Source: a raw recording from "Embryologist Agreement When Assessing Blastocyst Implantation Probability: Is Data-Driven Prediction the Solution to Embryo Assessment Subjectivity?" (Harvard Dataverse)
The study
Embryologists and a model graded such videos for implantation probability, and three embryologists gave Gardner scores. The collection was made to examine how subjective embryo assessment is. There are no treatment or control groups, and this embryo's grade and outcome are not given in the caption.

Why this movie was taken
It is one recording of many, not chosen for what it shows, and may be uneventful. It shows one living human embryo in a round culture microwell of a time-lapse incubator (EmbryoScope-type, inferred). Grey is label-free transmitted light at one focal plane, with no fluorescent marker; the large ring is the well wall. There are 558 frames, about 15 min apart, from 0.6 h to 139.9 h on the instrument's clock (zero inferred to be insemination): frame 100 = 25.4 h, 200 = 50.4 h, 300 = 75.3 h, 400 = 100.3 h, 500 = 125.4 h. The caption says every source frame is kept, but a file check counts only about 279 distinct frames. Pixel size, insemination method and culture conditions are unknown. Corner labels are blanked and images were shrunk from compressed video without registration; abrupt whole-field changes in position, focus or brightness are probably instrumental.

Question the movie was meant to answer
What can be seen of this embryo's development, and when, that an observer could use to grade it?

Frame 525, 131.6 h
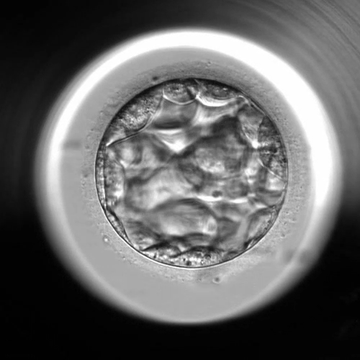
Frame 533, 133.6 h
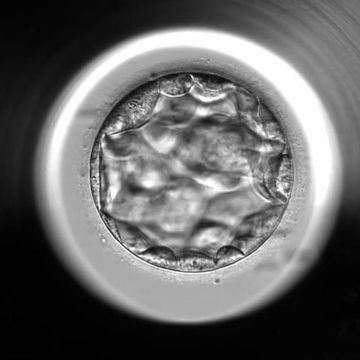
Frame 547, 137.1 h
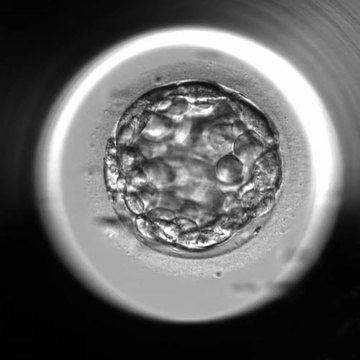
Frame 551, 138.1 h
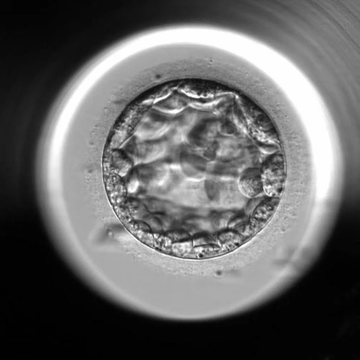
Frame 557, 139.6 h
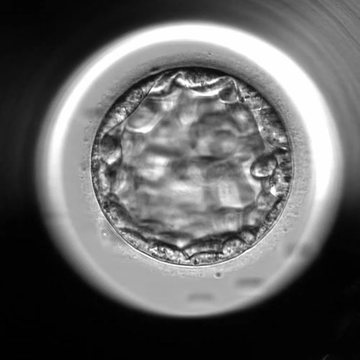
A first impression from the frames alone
The largest collapse starts from a smaller volume than the first one. Seen: the first sharp loss follows the widest outline at 133.6 h. The embryo then refills only partly and holds steady; by contact-sheet estimate its width at 135.6 h is about 5% below the peak (about 15% less volume if spherical). The largest loss at 137.1 h starts from that smaller plateau. Inference: a fixed critical size or tension is not enough to explain the collapses. The seal may have been weakened by the earlier leaks, by left-wall cells rounding from 135.9 h, or the wall may have contracted actively. Known: blastocysts commonly collapse and re-expand, but the mechanism in humans is unclear.

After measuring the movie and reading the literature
An embryo's biggest shrinkage began below maximum size
In one human blastocyst, a sudden loss of about a fifth of its outlined volume came at its widest size, while a later and proportionally larger loss (about 28%) started from a volume about 15% smaller.

A blastocyst inflates by pumping fluid into a cavity sealed by its outer cells, the trophectoderm. Human blastocysts often lose some of that fluid abruptly and refill (PMC11247853). The question is whether this embryo's largest loss began from a smaller volume than its first.

No mechanism can be tested here: there is no tracer, junction marker, chromosome label or tension measurement. Generality is also unsupported: 0 of 3 other movies repeat the pattern, and the only one with two clear losses, judged by eye, went the other way.

In this embryo the pattern is real. The outline grew to 204.1 px at frame 533, then lost about a fifth of its volume within one frame, with dents away from the zona. It refilled partly, lost another 8% at frame 538, refilled and wavered. At frame 546 it measured 192.9 px, 15.6% less volume than the peak if spherical. At 547 the embryo measured about 172.8 px, a 28% loss. Noise was 0.13 px and the well moved under a pixel, so the starting sizes are secure. A single plane could hide changes in depth, but the in-plane width itself fell.

"Largest" holds as a proportion. In absolute volume the excess, 0.24 against about 0.20 of the peak, is within outline error, and the zona outline recoiled equally in both. "Holds steady" is wrong, because leaks continued.

Two further comparisons argue that size alone did not decide these losses. Losses from 193.3 and 192.9 px were 8% and 28%. The embryo also passed 193 px safely both before the peak and at frames 554-558. It exceeded its old peak only in the final frame, too briefly to rule out a further collapse. A threshold in tension, which was not measured, remains possible.

The simplest account is a seal that varies in strength, at about 0.55, but it is loosely constrained. A left-wall cell rounds at 542-545 and two cells lie there at 546, just before the large loss, suggesting a division. That was seen before only 1 of 3 losses. A rounded cell in the same wall at 509-515 was followed by growth, and no clear division preceded the first loss. Active contraction is not excluded.

The dataset record does not mention collapse; the source paper was not reached. The papers opened report repeated losses of this size and an unresolved mechanism; the passages read do not compare starting volumes across successive losses. By one rule, over 50% loss, these are contractions. This is a measured single case of a known behaviour.

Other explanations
1. Division-linked leak (a specific form of the above): about 0.2. A left-wall cell rounds at 542-545 and two cells lie there at 546, one frame before the 547 loss. Against: this was seen before 1 of 3 losses; of 2 rounded-cell episodes noticed in the left wall, 1 (509-515) was followed by growth; no clear division was seen at the right wall before loss 1 nor at the left wall in frame 538. No chromosomes are visible and cells outside the focal plane were not surveyed.
2. Size or tension threshold, lowered for a while by loss 1 (softened wall or zona): about 0.25. For: later losses start smaller, at almost the same 193 px. Against: the embryo passed 193 px safely at 554-558, and equal starting sizes gave unequal losses. Exceeding the old peak rests on 1 final frame, so a loss soon after cannot be excluded. Tension was not measured; a threshold in tension, not size, survives.
3. Active contraction of the wall: about 0.15. For: abrupt whole-wall shrinkage with thick rounded cells at 547. Against: passive recoil after leakage would look the same, and the zona also recoiled (193 to 179 px).
4. Sampling missed the low point of loss 1: about 0.25 that this removes the size ranking. For: 15 min between frames, small absolute difference. Against: observed refill is about 3 px per frame. Starting sizes are unaffected.
5. Focus, drift or scale artefact: under 0.03.

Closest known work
Nearest paper opened: PMC11247853 (passages read). Human blastocysts collapse 1-6 times after full formation; the first such collapse shrinks 25.0 +/- 15.2%; two or more collapses go with aneuploidy, slower development and poorer trophectoderm. Same: repeated losses of this size. Left as new: only the comparison of starting volume across successive losses in one embryo, absent from the passages read.
- PMC6993166 (passages read): area before and after, largest contraction only; example at 133.1 h. Earlier contractions not compared.
- PMC6993169 (passages read): collapse means over 50% volume loss from maximum expansion; by that rule all losses here are contractions. Multiple collapses not analysed.
- PMC10546075 (passages read): meta-analysis; mechanism unclear; cites junction or sodium-pump failure in trophectoderm as a proposal.
- PMC3617173 and PMC3162003 (abstracts in search only): mouse blastocyst tight-junction regulation.
- Mouse work tying lumen collapse to dividing trophectoderm cells is recalled from memory; not found, not opened, a lead only.

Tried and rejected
- First two traces ran outside or cut inside the shadowed top edge; replaced by a check after inspecting unwrapped outlines.
- Hand polygons cut inside the edge and overstate both losses; replaced by edge-snapped outlines, kept as an error bound.
- Tracing other movies failed or latched on the zona; not used.
- Size changes at frames 470-495 were too noisy to rank as losses.
- A larger first loss hidden in the even frames: frame 534 was checked and is still the smaller proportional loss.
- Rounding as a sufficient cause: rejected.
- A literature search for the contraction paper by title was refused, no searches left.
- Could the data form produce it? There is no averaging or projection, but a single focal plane turns a solid into an outline. Unequal depth changes could alter volumes; the in-plane width itself fell from 204 to 193 px. In-plane width and height agree within about 3 px. Shrinking to 360 px and compression cannot produce an 11 px change. The 15-min sampling could understate any loss.

